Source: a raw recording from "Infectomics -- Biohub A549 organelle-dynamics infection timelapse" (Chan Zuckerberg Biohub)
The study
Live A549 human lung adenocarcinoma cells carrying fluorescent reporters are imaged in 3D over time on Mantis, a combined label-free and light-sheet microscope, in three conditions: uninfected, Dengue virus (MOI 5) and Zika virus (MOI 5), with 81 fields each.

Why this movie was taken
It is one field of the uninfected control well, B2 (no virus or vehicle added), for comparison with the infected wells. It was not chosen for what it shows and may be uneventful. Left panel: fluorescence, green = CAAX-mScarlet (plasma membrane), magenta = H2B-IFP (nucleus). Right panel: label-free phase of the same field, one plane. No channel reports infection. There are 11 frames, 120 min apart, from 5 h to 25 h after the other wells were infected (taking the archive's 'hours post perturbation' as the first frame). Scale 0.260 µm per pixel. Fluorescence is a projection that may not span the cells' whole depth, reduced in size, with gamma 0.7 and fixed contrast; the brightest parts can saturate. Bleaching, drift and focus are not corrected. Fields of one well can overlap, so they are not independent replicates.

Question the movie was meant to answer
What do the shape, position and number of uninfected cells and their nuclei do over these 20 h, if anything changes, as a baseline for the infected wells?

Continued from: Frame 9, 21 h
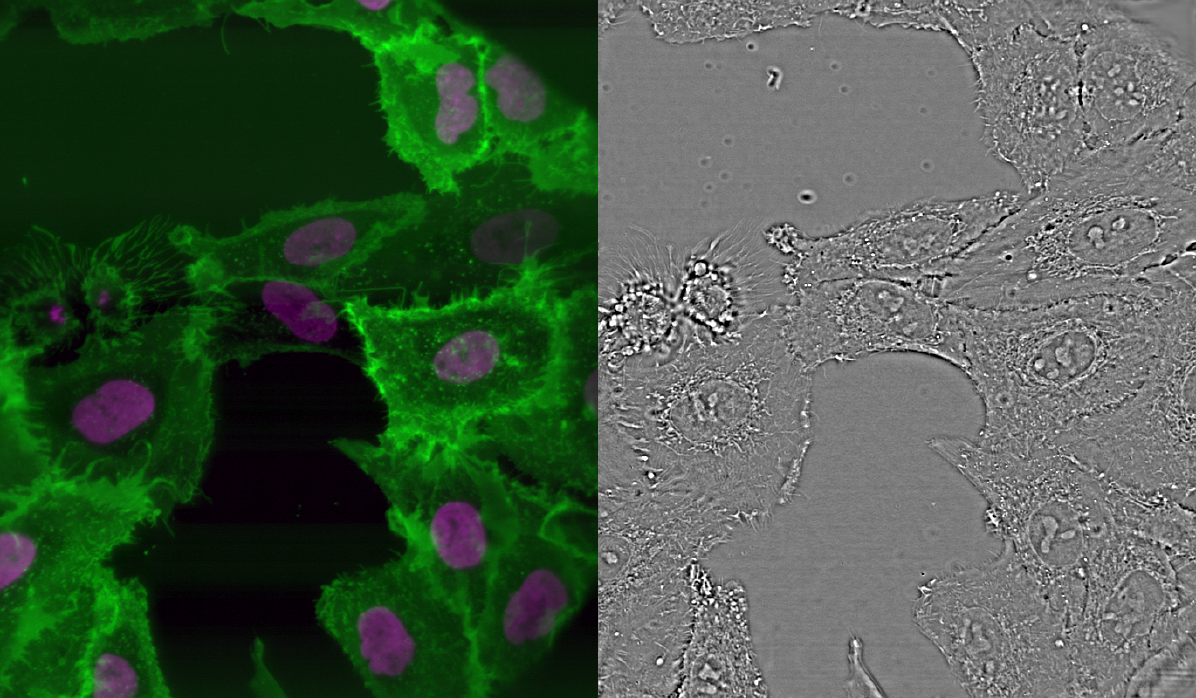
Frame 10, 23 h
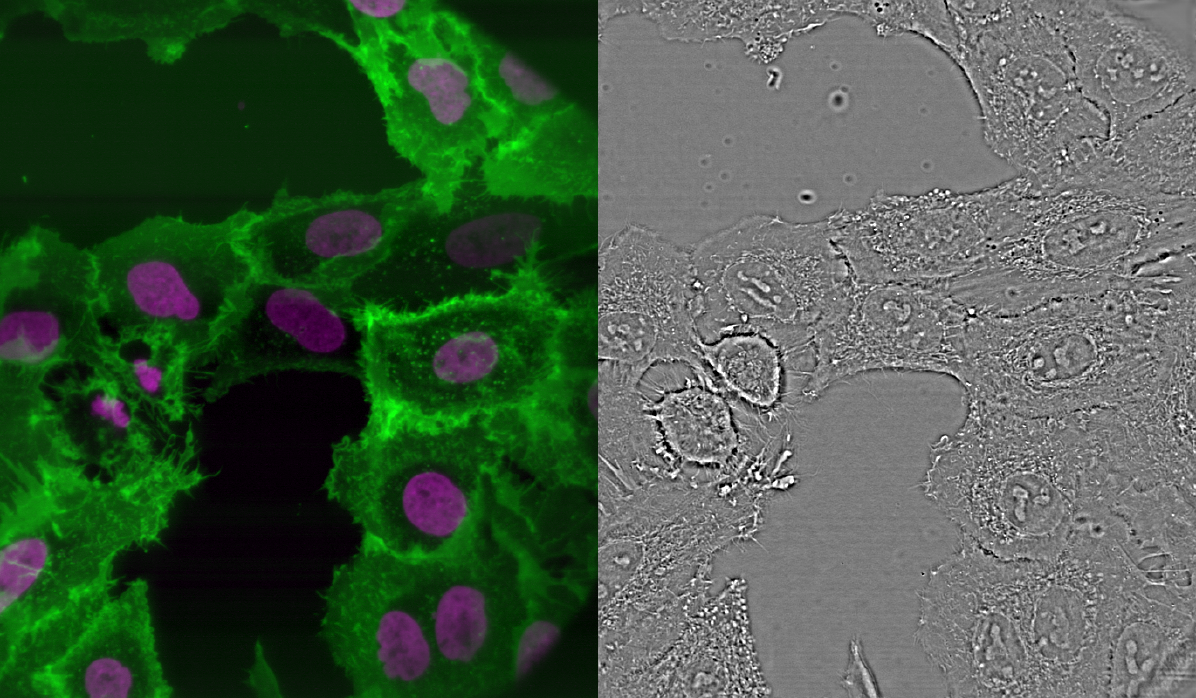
The first dividing cell has most likely completed division. Its two rounded bodies are replaced by two flat daughters with large interphase nuclei and, in phase, clear nucleoli, separated by a membrane seam. Survival supports cytokinesis over apoptosis. The retraction fibres are gone and the daughters fill that area, one of them rejoining the central island. Respreading took at most two hours, probably as integrin adhesions rebuilt after mitosis.

The neighbour below now appears to be dividing: two rounded cells lie side by side where its oval nucleus sat, each with an irregular, condensed H2B bar roughly across the line joining them, as expected in late anaphase or telophase. The same rounded pair drifting down while other cells arrived is possible but less likely.

In the lower island, two nuclei sit close together with no clear seam, where a membrane ridge separated two cells at 21 h. The left nucleus keeps its scalloped outline and its size of about 210 µm², so it has not just passed through mitosis. The second nucleus, of similar size, is probably the neighbour's, either brought in by migration with the boundary hidden in projection or joined by cell fusion. The narrow cell above resorbs its pointed process into a broad, spiked margin that advances into the central gap.

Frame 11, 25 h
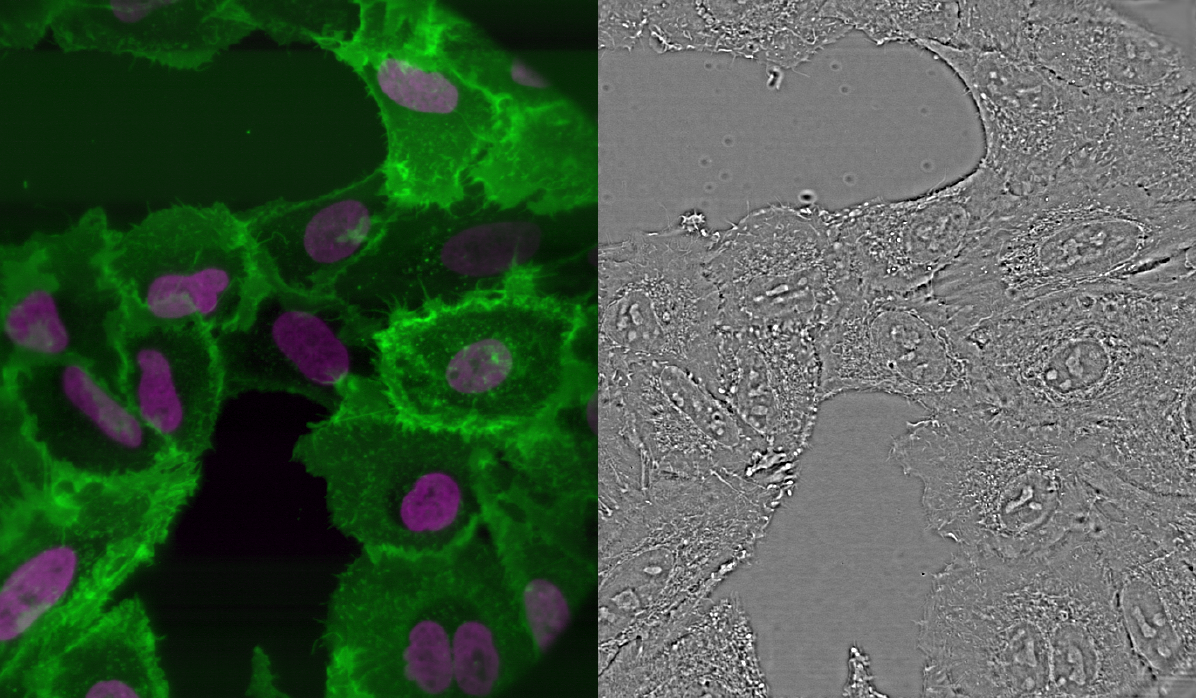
The second dividing cell has most likely finished cytokinesis. Its two rounded bodies are replaced by two flat daughters with a membrane seam between them, and phase shows nucleoli in both nuclei, so chromatin has decondensed and they have re-entered interphase. Both nuclei are elongated side by side, roughly along the earlier condensed H2B bars, perhaps because they re-formed in that orientation or were squeezed while spreading. This outcome weakens the alternative that the rounded pair at 23 h had drifted from the earlier division. One daughter now forms a smooth border of the central gap.

The cell above, probably a daughter of the first division, acquires a deeply lobed nucleus beneath overlapping membrane, while the upper-right cell's notched nucleus becomes oval, so nuclei both lose and gain lobes without virus. In the lower island, the two nuclei press closer and still show no seam, and organelles gather in one cluster beside both, favouring a binucleate cell, though overlap remains possible. One of the two still carries its scalloped edge.

Over 20 h, this field shows two likely divisions, a probable third, no evident death and continual edge remodelling. Cells now cover about 70% of the substrate instead of a little over a third. About 19 nuclei, several cut by the field edge, replace the initial dozen, but migration across those edges prevents calculating a growth rate.

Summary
These A549 cells stay spread while margins, contacts and neighbours keep changing, probably through actin protrusion, adhesion turnover and contractility. From 5 to 13 h, ruffles and tapered processes advance and withdraw, and the isolated upper cell repeatedly redirects its front. From 13 to 15 h the lower pair separates, while the upper cell meets both an arriving cell and the central island. Immigration or an unseen division crowds the lower island by 17 h. The left-hand and central groups meet at 19 h.

At 21 h the left-hand cell appears in late mitosis as two rounded, phase-bright bodies held by retraction fibres; a new seam at the upper right suggests another division just completed. By 23 h the rounded bodies have most likely become two flat daughters, while the neighbour below shows paired condensed H2B bars. Its probable daughters are flat with nucleoli by 25 h. In the first of these divisions, rounding opens a contact that respreading restores within two hours. Spreading, migration and division raise cell cover from a little over a third of the substrate to about 70%, leaving two large gaps, without evident death.

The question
The movie answers partly. Uninfected cells remain spread but continually reshape and move; substrate-bound debris shifts by no more than about 0.5 µm between 5 and 25 h, so the central island's advance is not stage drift. Nuclei are mostly smooth ovals, but several are notched or lobed: some recover, while one in the lower island stays scalloped from 17 to 25 h. Visible nuclei rise from about a dozen to about 19, with two likely divisions (21–25 h), a probable third (by 21 h) and clear immigration (13–15 h). Rates of growth, division and death cannot be derived: cells cross the borders, two-hour gaps can hide mitoses, and the projection may miss nuclei. One field cannot represent the well, and without infected wells here no viral effect can be judged.

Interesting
1. One lower-island cell appears binucleate at 23–25 h, where two cells with a membrane ridge between them lay at 21 h. One nucleus keeps its scalloped outline and size, so failed cytokinesis in that interval is unlikely; fusion, or a neighbour hidden by overlap, fits better. I am moderately confident in the missing seam, not in its cause. Full z-stacks and imaging every 5–10 min would help. Another field of this uninfected well holds a cell with two large nuclei and a small one from 5 to 25 h, so multinucleation must be scored against this baseline.

2. Nuclei deform and recover. In the central island two H2B bodies at 5 h, joined by a thin neck at 7 h, fill out into one oval by 21–25 h, growing from about 120 to 250 µm² in projection. The left-hand cell's nucleus is waisted at 13–17 h, smooth at 19 h and divides by 21 h. Pressure from overlapping neighbours could pinch them; part of the first change could come from chromatin outside the imaged depth. The change is clear, the cause a guess. Z-stacks, lamin imaging and myosin inhibition would test this; lobing alone should not be scored as viral damage.

3. Free edges become smooth concave arcs between contacts (19–25 h). Contractile actomyosin bundles could tension them; I am fairly sure of the shape, less of the mechanism. Actin and phospho-myosin staining, laser cutting and blebbistatin would test it.

